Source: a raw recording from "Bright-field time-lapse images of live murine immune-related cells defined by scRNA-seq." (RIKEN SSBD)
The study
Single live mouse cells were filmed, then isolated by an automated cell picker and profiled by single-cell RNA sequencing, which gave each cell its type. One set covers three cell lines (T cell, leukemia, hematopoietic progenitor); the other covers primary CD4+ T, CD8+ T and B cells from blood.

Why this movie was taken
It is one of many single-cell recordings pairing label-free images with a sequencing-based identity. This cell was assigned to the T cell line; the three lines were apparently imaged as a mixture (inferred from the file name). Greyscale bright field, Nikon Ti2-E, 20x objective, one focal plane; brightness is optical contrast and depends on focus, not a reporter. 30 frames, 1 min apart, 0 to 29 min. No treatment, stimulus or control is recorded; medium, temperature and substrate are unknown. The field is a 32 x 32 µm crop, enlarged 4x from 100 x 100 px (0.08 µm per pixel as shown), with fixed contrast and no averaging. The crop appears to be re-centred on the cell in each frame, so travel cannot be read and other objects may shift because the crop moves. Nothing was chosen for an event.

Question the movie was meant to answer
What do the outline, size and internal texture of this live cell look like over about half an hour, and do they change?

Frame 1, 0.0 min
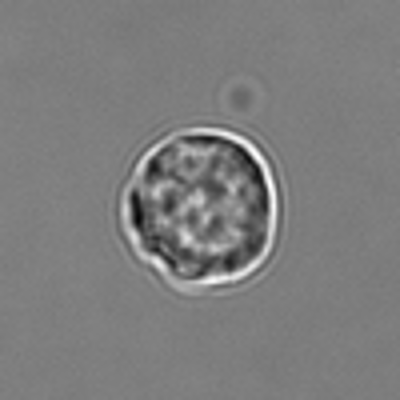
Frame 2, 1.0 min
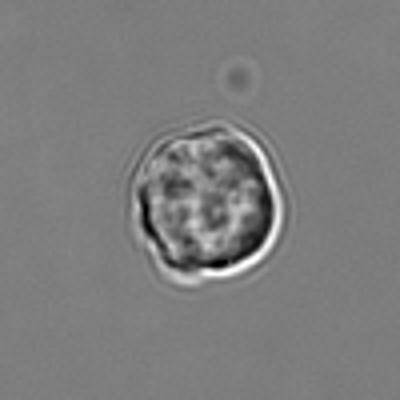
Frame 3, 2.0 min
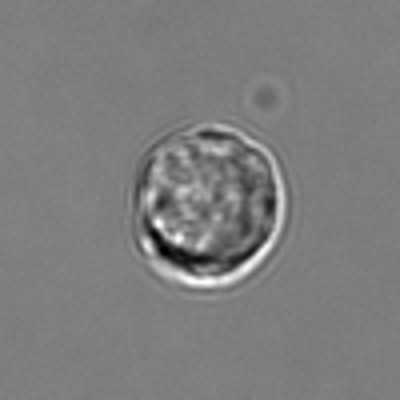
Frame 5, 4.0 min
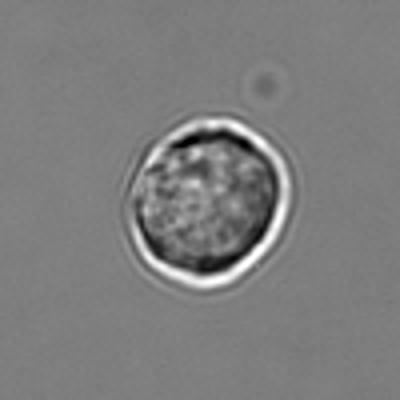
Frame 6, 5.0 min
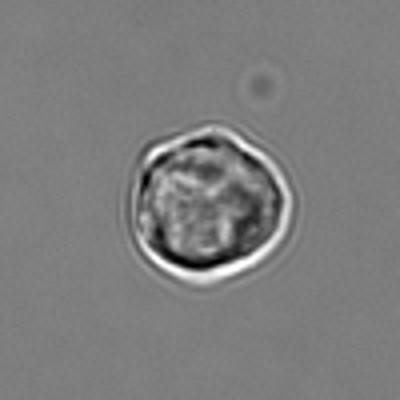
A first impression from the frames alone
The cell turns without travelling, as if held at one place. Seen in the frames: although the crop follows the cell, the particle stays at nearly the same bearing and at about 9-11 µm from the cell centre throughout, wandering only 1-2 µm with little net change (rough readings from the contact sheets). Established knowledge: a free micrometre-sized particle would diffuse away within minutes, so this one is probably stuck to something. It cannot be fixed to the turning cell body, because it would then be carried around. Inference: the cell rotates in place, so it may be pivoting on a small contact with the substrate or sitting in a shallow trap. Real rotation without net translation would be an unusual mode for a T cell, which is normally described as either still or crawling.

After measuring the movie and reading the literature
Cell's dent circles while cell stays put
In one of six filmed cells, a rounded T cell line cell stayed within about three micrometres for half an hour while a dent in its edge moved most of the way round it; whether the whole cell turned, and what held it, is not settled.

The first reader saw a cell turning without travelling. Three tests that this needs could not be run: the uncropped field, imaging of any adhesion, and gentle flow. A fourth was run and came out weak: whether the cell's interior turns with its edge.

What holds up, in one cell. A blurred speck stays 9.3-11.6 µm from the cell centre at a bearing of 62-77°. It moves with the background pattern between crops, apart from a smooth drift under 0.75 µm and an early contrast change, as expected of debris stuck to a slightly drifting dish. Attachment is inferred. The cell's displacement levels off near 2 µm², well below my rough estimate for a freely resting sphere.

What turns is less certain. A dent tracked through all 30 frames moves 288° counter-clockwise (depth p < 0.005, net p = 0.02 against shuffled frames). The first fifteen frames alone show no such trend, and the last twelve (+138°) do not reach significance on net angle. Interior texture matches best when turned at the dent's own rate, but not clearly better than no turning (t 1.2-1.5); its separate steps sum to only 38° in frames 19-30, and its early sign is reversed. A dent travelling round a nearly still body therefore remains a serious rival.

Counts. The combination occurs in 1 of 6 movies. Two others also stay within 3.5 µm, but their displacement keeps growing; other4 and other3 reach 6 and 11 µm, and one crawls tens of micrometres, so the method sees travel. None of the five has a significant dent circuit over 30 frames, though two show significant clockwise drift in shorter windows.

Could processing have made it? Re-centring the crop hides travel, which is why speck and background were used. It shifts but does not rotate the image, so it cannot make a dent circle. Enlargement from 100 px limits texture tests, 1-min sampling can alias fast turning, and one focal plane can make rolling look like changing texture. Choosing this movie after looking weakens its p values.

The simplest account is a loosely held cell moved by heat and its own shape changes. Thermal rotation would give about 58° in 11 minutes, so if the body truly turned 138° some active drive is likely; that is untested. A pivot, trap or unusual mode of T cells is not shown.

The record is silent and the probable source paper could not be opened. The nearest work opened is flow-driven rolling of HL-60 cells; what is left is a single cell whose dent circles without flow being recorded or the cell leaving.

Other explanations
These overlap.
1. A dent or contraction travelling round the rim of a body that turns little (about 40% as the main cause of apparent turning). For: interior evidence is weak (t 1.2-1.5) and its steps sum to only 38°. Against: interior correlation peaks at the dent rate, offset 0°.
2. Whole-body turning about one small adhesion (about 20%). Fits; needs interference imaging and flow, neither possible here.
3. Shallow trap or microwell (about 10%). No wall seen in the 32 µm crop; substrate unknown.
4. Particle fixed in camera or optics (about 10%). Smooth drift and changing contrast argue against. The travel limit would then hold only in the camera frame.
5. Cell, speck and dish all moving together: cannot be excluded beyond the camera frame, but is not cell travel.
6. Stage jitter producing the steps (under 5%). Steps do not correlate between movies (simultaneous recording not known) and other6 has lag-1 MSD of only 0.38 µm².

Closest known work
Nearest opened: PMC5349612 (passages), label-free rotation tracking of HL-60 cells rolling under flow. Same: features in the cell image give rotation of a leukocyte-like cell. Different: shear-driven, with turning coupled to travel. Left as new: one cell with a circling dent, no recorded flow and almost no travel.
PMC3212573 (passages): side bumps moving rearward on tail-attached and swimming Dictyostelium. Same: a surface deformation travelling along a poorly adherent cell (rival 1). Different: an amoeba, a minute per bump, bumps rather than a dent, front to rear rather than round.
PMC5491521 (search abstract only, not opened): confined Brownian motion of bacteria held by reversible tethers; different organism and scale.
PMC11081631 (passages): same picking method; no rotation in the passages read.

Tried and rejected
Gaussian fits of the particle were contaminated by the cell halo; their sub-pixel phase test (resultants 0.30, 0.18) is unusable, and template registration replaced it (synthetic 0.5 px shift recovered). Outline-only correlation gave 180° ambiguities, and frame-by-frame dent picking jumped; a best-path dent track replaced it. Synthetic rotations of 10, 25 and 60° were recovered. Background tracking of other5 failed in several steps (correlation down to 0.12, shifts at the search limit), so it is only a rough crawling control. My first report called staying put common on 2 of 5; their MSD does not plateau, so that is narrowed. Uncropped-field tracking, interference imaging or TIRF, and a flow test could not be run.

